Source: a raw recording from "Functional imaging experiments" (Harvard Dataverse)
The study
Two-photon imaging of one mushroom body output neuron type (MBON03, MBON04 or MBON22) in each of 27 tethered Drosophila, single- or group-housed. Each fly has five 5-min trials: alone (control), before, during, 1 h after and 2 h after a second fly enters the arena; some single-housed flies apparently never met one.

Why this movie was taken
It is trial 4 of 5 for one adult female, inferred from its file label to be group-housed, head-fixed on an air-supported ball; the second fly entered 1 h earlier and is still present. MBON03 (MBON-beta'2mp) neurites express GCaMP6s and tdTomato. One field, three panels: top, GCaMP6s (green, calcium); middle, GCaMP6s dF/F, black (0 or less) to pale yellow (1.5 or more), F0 being each pixel's 20th percentile; bottom, tdTomato (magenta, structural, calcium-insensitive). Single plane, 0.311 µm/pixel, orientation unknown; 300 frames 1 s apart, each the mean of 8 raw frames, aligned and smoothed. No timed stimulus; walking and encounters are not shown. Focal drift, deformation and bleaching are uncorrected, so changes shared with tdTomato may not be calcium. The authors excluded the first minute, when scan onset appeared to affect fluorescence.

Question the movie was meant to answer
Does MBON03 calcium change during this trial, where and when, and is any change independent of tdTomato?

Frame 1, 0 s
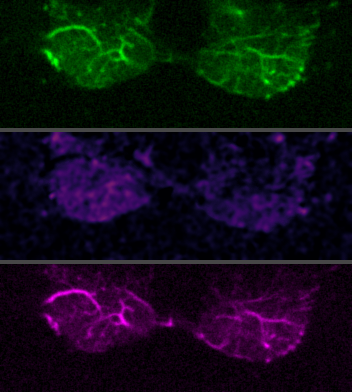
The paired arbors on either side of the midline belong to MBON03, an output neuron present as one cell per hemisphere (PMC4273437). In other work it is glutamatergic, and reward and punishment learning shift its odour drive in opposite directions (PMC4416108), so plasticity at its Kenyon-cell input in the β'2 compartment can change how strongly it biases approach or avoidance. Each arbor has thick branches feeding a fine, diffuse neuropil, probably its dendritic field, and a thin neurite spans the midline. GCaMP6s reports calcium entering with synaptic drive and spiking, while tdTomato outlines the same branches whatever their activity. The trial asks whether calcium shifts spontaneously in a group-housed female an hour after a companion arrived.

At the start, MBON03's fine neuropil already sits above its own low-end baseline on both sides. The rise is small, with dF/F about 0.23 in one arbor and 0.16 in its partner. The first arbor's thick curved branch is raised slightly less than its neuropil, about 0.15, although both reporters fill it, so the elevation is not simply brightness following neurite thickness. This could be resting calcium in the fine processes, but scan onset, later bleaching or a focal offset could also raise the first frame, and one tdTomato image cannot exclude them.

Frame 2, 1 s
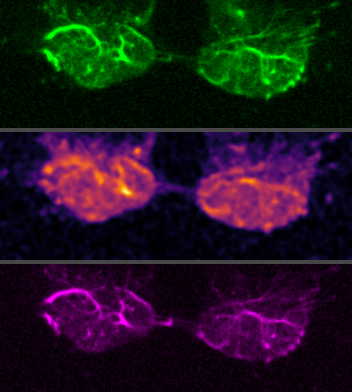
MBON03 now shows a strong calcium rise in both hemispheres at once. Within one second GCaMP6s dF/F climbs from about 0.2 to between 0.6 and 0.7 across both β'2 arbors, so the earlier imbalance between sides nearly disappears. The thick curved branch joins in, rising from about 0.15 to about 0.9, and the midline neurite rises weakly, so the signal now includes main branches as well as fine neuropil. tdTomato in the neuropil gains only about 10 to 20 percent while GCaMP6s gains about half, which favours calcium over a general gain in fluorescence.

Some branches are rearranged in both reporters, so the plane has shifted slightly. The hottest spot, at a branch junction that is also brighter in tdTomato, is therefore partly focal. Shared Kenyon-cell drive or a change in fly state could produce such bilateral synchrony, but a response to scan onset is now the likelier cause. The same fly's other four trials, including the one recorded alone, also open with a bilateral step within the first second or two.

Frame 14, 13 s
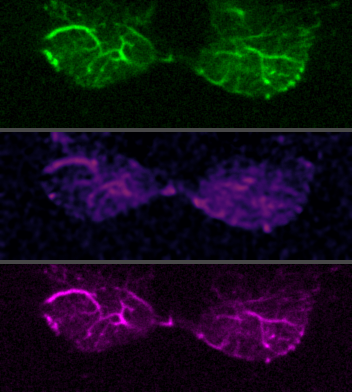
MBON03's early bilateral calcium elevation subsides over this interval. GCaMP6s dF/F in the fine neuropil holds near 0.6 to 0.7 until about 4 s, drops to 0.3 to 0.4 by 7 s and reaches about 0.2 to 0.25 by 13 s. The arbor with the curved branch ends no higher than at the first frame, while its partner stays somewhat above it. The curved branch and the branch junction peak well above 1 at about 2 s and fade more slowly, still near 0.6 at 11 s. tdTomato ends about as bright as it began, so falling calcium is the better explanation for the diffuse loss.

The thick-branch pattern is less secure, because tdTomato shows branches entering and leaving the plane, and around 7 s both reporters dim together, a focal excursion. GCaMP6s normally clears within a second or two of a brief burst, so this slower decline probably reflects waning input or firing. A comparable bilateral decline follows scan onset in the same fly's other trials, including the one recorded alone, so this one need not involve the companion.

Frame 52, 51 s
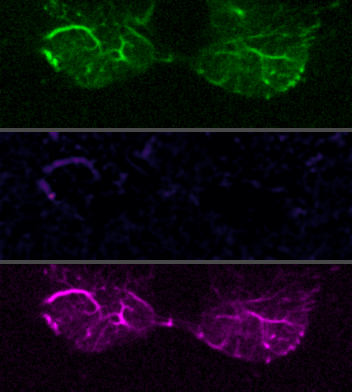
MBON03's diffuse calcium falls to its low baseline in both β'2 arbors, but not in one smooth decline. At 15 s both arbors rebound together within about a second, to dF/F near 0.4 in the fine neuropil and near 1 in the thick curved branch. GCaMP6s far outpaces tdTomato there, so this is probably a real shared rise, although the low reading just before it at 14 s is a focal dip. By 19 s the neuropil has already faded to about 0.25 to 0.3, while the curved branch stays bright. By 32 s the neuropil on both sides is at or below F0, with tdTomato almost unchanged, so calcium is low.

A weaker rise follows from about 37 to 45 s, favouring the partner, which reaches about 0.2 at 40 s against 0.12 opposite. tdTomato keeps nearly the same branches and brightness at 40 and 51 s, so calcium probably contributes. The bright partner branches at 45 s are less secure because they also brighten in tdTomato.

The 15 s rebound makes a single decaying scan-onset response less sufficient; fluctuating Kenyon-cell input or fly state could contribute. All of this still falls within the excluded first minute.

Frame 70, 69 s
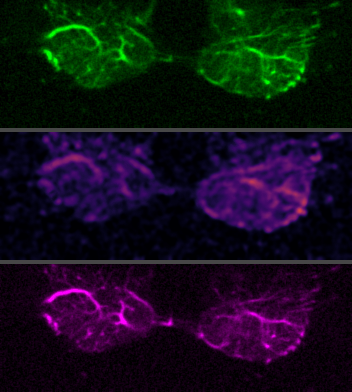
MBON03 calcium rises again in both β'2 arbors, and by 69 s the partner arbor exceeds the one with the thick curved branch. After weak, patchy signal at 54 s and a return to near F0 around 60 s, GCaMP6s dF/F climbs modestly through 63 and 66 s, broken at 65 s by a focal dip shared with tdTomato. By 68 s both arbors are raised to a similar degree. At 69 s the partner's fine neuropil reaches about 0.25 to 0.3, with 0.4 to 0.65 along its main branches and outer edge, while the opposite neuropil levels off near 0.2.

tdTomato shows nearly the same branches at 51 and 69 s and is only about 5 percent brighter, while GCaMP6s in the partner's neuropil is nearly half brighter, so a calcium increase is the better reading. The patches at 54 s are weaker evidence because branches shift in both reporters.

This rise falls after the excluded first minute, making scan onset a less likely cause. Renewed Kenyon-cell drive shared by both sides probably contributes, perhaps with a change in fly state, though no trigger is shown.

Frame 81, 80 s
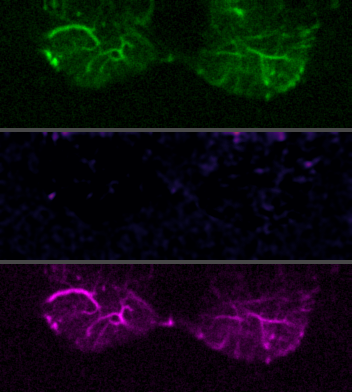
MBON03's calcium elevation ends within about 7 s, and the two β'2 arbors leave it at different times. The partner arbor holds its diffuse signal to 71 s, with dF/F near 0.3 in its neuropil and up to about 0.9 at its main branch and outer edge, while the neuropil of the arbor with the curved branch is already fading. By 73 s that arbor is near F0, and the partner keeps only about 0.2 before reaching F0 by about 76 s.

From 76 to 80 s the arbor with the curved branch sinks below F0, with GCaMP6s about 15 percent under its usual low level. tdTomato is hardly changed, so its calcium has probably dropped to an unusually low point while the partner merely returns to baseline.

Closely matching tdTomato views at 71 and 78 s show both arbors losing GCaMP6s signal with little structural loss, so calcium really falls. The partner's branch spots that reappear at 78 s coincide with the 71 s hot spots, so focus probably inflated the branch peaks.

The first drop fits GCaMP6s clearing after Kenyon-cell drive weakens. The lag and the one-sided trough suggest partly side-specific input or inhibition, though no cause is shown.

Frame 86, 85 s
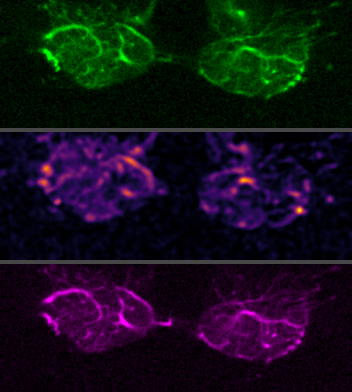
MBON03 calcium rises again, and the two β'2 arbors now start about 3 s apart. The partner arbor leads: within one second, by 81 s, GCaMP6s dF/F goes from near F0 to about 0.16 across its fine neuropil, while the arbor with the curved branch, recovering from its trough, stays below 0.1 until 83 s. That arbor begins to rise at 84 s and by 85 s reaches about 0.25 to 0.3, overtaking the partner, whose signal holds near 0.2 but becomes patchier.

tdTomato keeps almost the same brightness in the partner from 80 to 82 s, so its rise favours calcium. In the other arbor's fine neuropil tdTomato gains about 9 percent from 83 to 85 s while GCaMP6s gains about 40 percent, so focus explains only part of that rise. The peaks near 0.9 along the medial loop and outer edge are less secure, because those branches come into focus in both reporters.

GCaMP6s rises too quickly to explain the lag. With the earlier staggered decay, this strengthens the case for partly side-specific Kenyon-cell drive or inhibition, although drift to a new depth could contribute.

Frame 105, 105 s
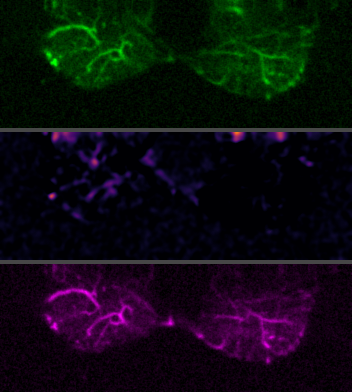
MBON03's calcium drops on both sides by 88 s, but the arbor with the curved branch rebounds alone one second later. At 89 s its GCaMP6s dF/F reaches about 0.25 in the neuropil and 0.6 in the curved branch, while the partner reaches only about 0.12. tdTomato is nearly unchanged from 88 to 89 s, so calcium is the better reading. After another dip near 92 s, a low bilateral signal of about 0.1 to 0.2 runs from about 95 to 100 s. At 102 s the arbor with the curved branch still holds about 0.2 in its neuropil while the partner is below 0.1, and both fall to about F0 by 105 s.

tdTomato shows the plane returning at 102 s to nearly its 85 s layout, and the same hot spots return with it, so those peaks are mainly focal. In that matched view the partner's neuropil is clearly dimmer in GCaMP6s, and the opposite arbor's somewhat dimmer, supporting lower calcium and probably weaker Kenyon-cell drive or more inhibition, mostly on the partner's side. The 105 s drop coincides with a plane shift, so only part of it is certainly calcium.

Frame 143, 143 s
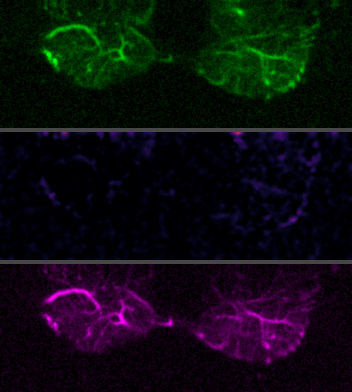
MBON03 calcium now rises mainly on one side, in its strongest event since the first minute. After a brief rise at 110 to 111 s, about 0.15 and confined to the arbor with the curved branch, that arbor jumps within a single second at 114 s. GCaMP6s dF/F reaches about 0.35 to 0.4 throughout its fine neuropil and about 0.7 in its curved branch, then declines over the next 5 to 6 s. The partner joins weakly, reaching about 0.15 to 0.2. tdTomato keeps nearly the same branches from 113 to 114 s and brightens only about 5 percent while GCaMP6s gains about a third, so calcium really rises. The hot spots on the medial loop and outer edge at 115 to 117 s follow a plane change and are partly focal.

A smaller rise, about 0.15 and again confined to the arbor with the curved branch, appears at 137 s and fades within a few seconds; tdTomato shows nearly the same branches there at 130 and 137 s. The branch-outlined pattern at 124 s accompanies a changed layout and is probably focal.

Unequal Kenyon-cell drive, inhibition or dopaminergic tuning between hemispheres could produce this; a companion-related cause cannot be judged.

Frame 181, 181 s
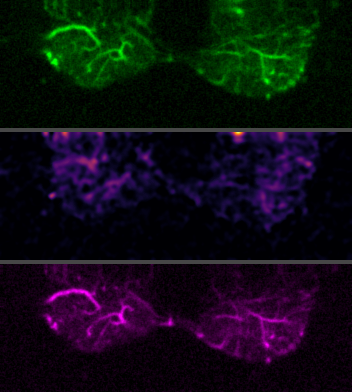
MBON03 activity favours the partner arbor early in this interval, falls on both sides, and then rises in both together. From about 161 s the partner's GCaMP6s dF/F climbs to about 0.3 in its fine neuropil at 164 s, while the arbor with the curved branch reaches only about 0.15, mostly patchy. tdTomato has nearly the same layout at 155 s, when GCaMP6s was much lower in the partner, so calcium probably rises there, although focus sharpens the arched-branch and outer-edge peaks. From 167 to 169 s both reporters dim and rearrange, so the near-complete loss then is uninformative. By 172 s the plane has returned and the partner's neuropil sits below F0, so its rise has ended.

Both arbors climb from about 175 s and peak at 178 s, with dF/F about 0.25 in the partner and 0.15 to 0.2 opposite. They remain raised at 181 s, about 0.1 to 0.15, after the plane has shifted. tdTomato is no brighter at 178 s, which favours calcium.

The change of leading side argues against a fixed bias toward one hemisphere. Fluctuating Kenyon-cell drive or inhibition, partly shared and partly local, could explain it.

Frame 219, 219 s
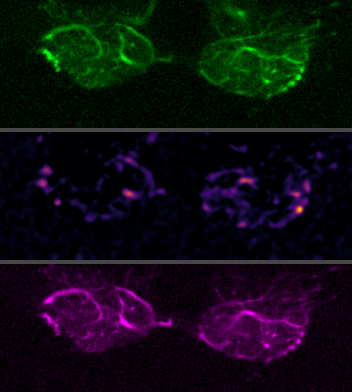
MBON03 returns to low calcium in both β'2 arbors, broken by one modest shared rise. The elevation present at 181 s lasts to about 184 s and is gone by 187 s. From 200 s GCaMP6s dF/F climbs in both arbors and peaks between about 201 and 203 s, at roughly 0.2 to 0.3 across the fine neuropil on both sides. tdTomato also brightens, by about 10 to 15 percent at 203 s, as the medial loop and arched branch come into the plane, so their hot spots are mainly focal. At 195 s, however, tdTomato shows a closely similar layout while GCaMP6s relative to tdTomato is about a fifth lower, so part of the diffuse rise is probably calcium.

The end of the rise is obscured by a plane shift at 205 to 207 s. The neuropil then stays near F0 through 219 s, apart from weak signal near 211 s and a very faint haze at 213 s. The bright branch outlines at 219 s repeat those at 194 s in the same layout and mostly reflect focus.

Brief Kenyon-cell drive common to both hemispheres could produce the shared rise, but no trigger is shown.

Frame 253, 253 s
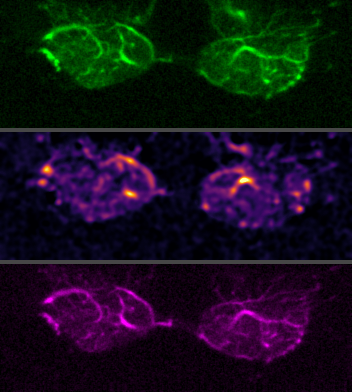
MBON03 calcium rises three times in this interval. At 228 to 230 s the partner arbor rises almost alone, to dF/F about 0.17 in its fine neuropil, while the arbor with the curved branch stays near F0. From 238 to 242 s both arbors rise together to about 0.2 to 0.25. The partner falls by 243 s and the other arbor about 2 to 3 s later, as the plane moves away.

When the plane returns at 248 s the neuropil is low again, so the 238 s rise had largely ended. The third and strongest rise follows, led by the partner: its neuropil reaches about 0.36 at 250 s, when the arbor with the curved branch is at about 0.26 and still climbing toward its peak near 252 s. tdTomato gains only about 4 to 7 percent from 248 to 251 s, so focus or bleaching cannot explain it. Both neuropils still hold about 0.3 at 253 s. The medial loop and arched main branch then exceed 1 locally, but they are also coming into focus, so those peaks are partly structural.

Shared Kenyon-cell drive with a short local delay, or a change in fly state, could produce this; no encounter is shown to link it to.

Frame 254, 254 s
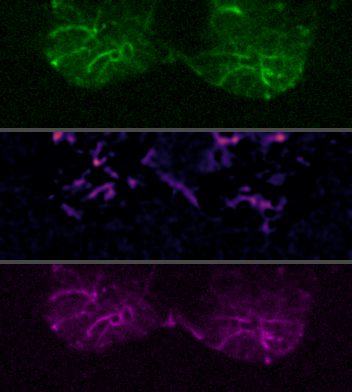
MBON03's tissue moves to a different depth within this second, so the abrupt loss of diffuse GCaMP6s signal cannot be read as the end of the 253 s calcium rise. dF/F in the fine neuropil falls from about 0.3 to around F0 on both sides, while tdTomato shows the arched main branch and medial loop replaced by other branches. So complete a loss in one second would also be fast for GCaMP6s, which normally decays over a second or more. The tdTomato haze between branches dims too, by about 17 percent in one arbor and 24 percent in the other, against about 28 percent for GCaMP6s. Most of the drop is therefore shared with the structural marker, leaving only a modest fall that could be calcium, clearer on the side of the curved branch.

The oblique neurite reaching across the midline now carries a weak signal of about 0.3, but it also comes into view in tdTomato, as do the remaining branch signals. These report which processes are in focus rather than new activity. Brain movement, perhaps from the fly's own muscles, is a likely cause, though behaviour is not shown.

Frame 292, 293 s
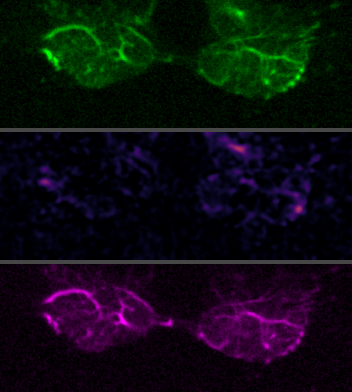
MBON03 shows a clear calcium rise that becomes largely confined to the arbor with the thick curved branch, then returns to low signal on both sides. By 256 s the plane is back and both neuropils are near F0, so the 253 s elevation has ended. The partner alone then shows weak diffuse rises, about 0.1 to 0.15, at 257 to 260 s and again at 265 s.

At 273 to 274 s both arbors begin to rise, to about 0.13 to 0.15 although tdTomato is about 10 percent below its usual level. They then diverge: by 279 s the arbor with the curved branch reaches about 0.3 throughout its fine neuropil and about 0.6 to 0.7 in its curved branch, while the partner stays near 0.12. The rise fades over the next 4 to 7 s and is near F0 by 286 s. tdTomato keeps nearly the same branches and brightness from 279 to 284 s, so calcium really falls, although the curved branch's peak may be partly focal. Patchy branch signals at 289 to 292 s mainly follow focus.

This is strong support for side-specific activity, probably from unequal Kenyon-cell drive or local inhibition. No trigger is shown, so it cannot be tied to the companion.

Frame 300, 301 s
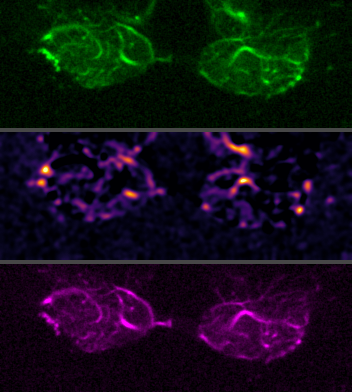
MBON03 ends the trial with one more calcium rise shared by both β'2 arbors, led by the partner. The partner's fine neuropil climbs from 294 s and reaches GCaMP6s dF/F of about 0.3 by 296 s, while the arbor with the curved branch is at about 0.2. That arbor fills in by 297 s and peaks near 0.3 at 298 s; by 299 s both are fading, the partner faster. tdTomato keeps largely the same branches from 295 to 299 s without brightening, so the diffuse rise and the lag of about 2 s probably reflect calcium.

The final fall by 301 s is less clean, because tdTomato shows the medial loop and arched branch coming into the plane; the bright spots on them are largely focal. Still, this layout resembles the 253 s view yet has much weaker diffuse signal, so calcium is probably low again, more completely in the partner.

Kenyon-cell drive reaching both sides, with local differences in input or inhibition, could explain this. The trial thus supports recurrent calcium fluctuations, some independent of tdTomato, but no social trigger.

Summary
MBON03, one cell per hemisphere, collects Kenyon-cell input in the β'2 compartment. In other work it is glutamatergic, and learning shifts its odour drive (PMC4273437, PMC4416108). GCaMP6s reports calcium entering with synaptic drive and spiking, while tdTomato shows which neurites are in the plane.

Both arbors rose together at 1 s, rebounded together at 15 s and reached low baseline by 32 s. After the excluded first minute, calcium kept fluctuating, with neuropil dF/F usually 0.15 to 0.4 at peaks. The partner arbor led a bilateral rise at 69–71 s; the arbor with the curved branch then sank unusually low at 76–80 s. The partner rose at 81 s, the other arbor at 84–86 and again at 89 s. The curved-branch arbor jumped within one second at 114 s, with weak partner involvement, and rose slightly at 137 s. The partner dominated at 164 s and rose almost alone at 229 s. Both rose at 178, 201–203, 239 and 250–253 s. The curved-branch arbor dominated at 279 s, and a shared rise came at 296–298 s.

Shared Kenyon-cell drive with local differences in input or inhibition probably produced this pattern. Repeated depth shifts altered the branch signals.

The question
Mostly answered. MBON03 calcium does change, as brief rises lasting a few seconds through the fine neuropil of one or both β'2 arbors. The best tdTomato-independent evidence after the first minute is the rise at 69 s compared with 51 s, the fall from 71 to 78 s, the one-second jump at 114 s, the rise from 248 to 251 s, the fall from 279 to 284 s, and the rise at 296–298 s. GCaMP6s changes in these by about a fifth to a half in the leading arbor while tdTomato changes by a few percent.

Many branch hot spots are focal, as at 103 and 301 s. The early surge is probably a scan-onset response, because all five trials of this fly open with one. Fluctuations of similar size also occur when this fly is alone, so their presence does not require a companion. Without behaviour or more flies, no change can be tied to the companion or to housing.

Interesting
The leading side changed: the partner at 69, 164, 229, 250 and 296 s, the other arbor at 89, 114, 137 and 279 s. The arbors still co-varied (correlation about 0.65 after the first minute, against 0.73 to 0.86 in this fly's other trials), but they differed from each other more than the two halves of either arbor did. Local input or inhibition may partly uncouple the hemispheres. Confidence is moderate. Fast volumetric, motion-corrected imaging could measure lags, with Kenyon cells or dopamine neurons imaged alongside.

The plane moved back and forth roughly every 8 to 10 s. The partner's arched branch brightened with depth, but neuropil GCaMP6s relative to tdTomato did not follow it (correlation 0.1 or less), and faster shifts did not coincide with larger calcium changes. Rhythmic muscle movement is a guess at the cause. Relating tdTomato displacement to ball rotation and video of the fly would test it.

A process outside the partner arbor is bright in GCaMP6s but faint in tdTomato throughout, with a ratio about seven times that of the arbors. It could have high resting calcium, unequal reporter expression, or belong to another cell. The mismatch is clear, its meaning uncertain. High-resolution stacks with antibody staining for both reporters, and calcium-free saline, could separate these.

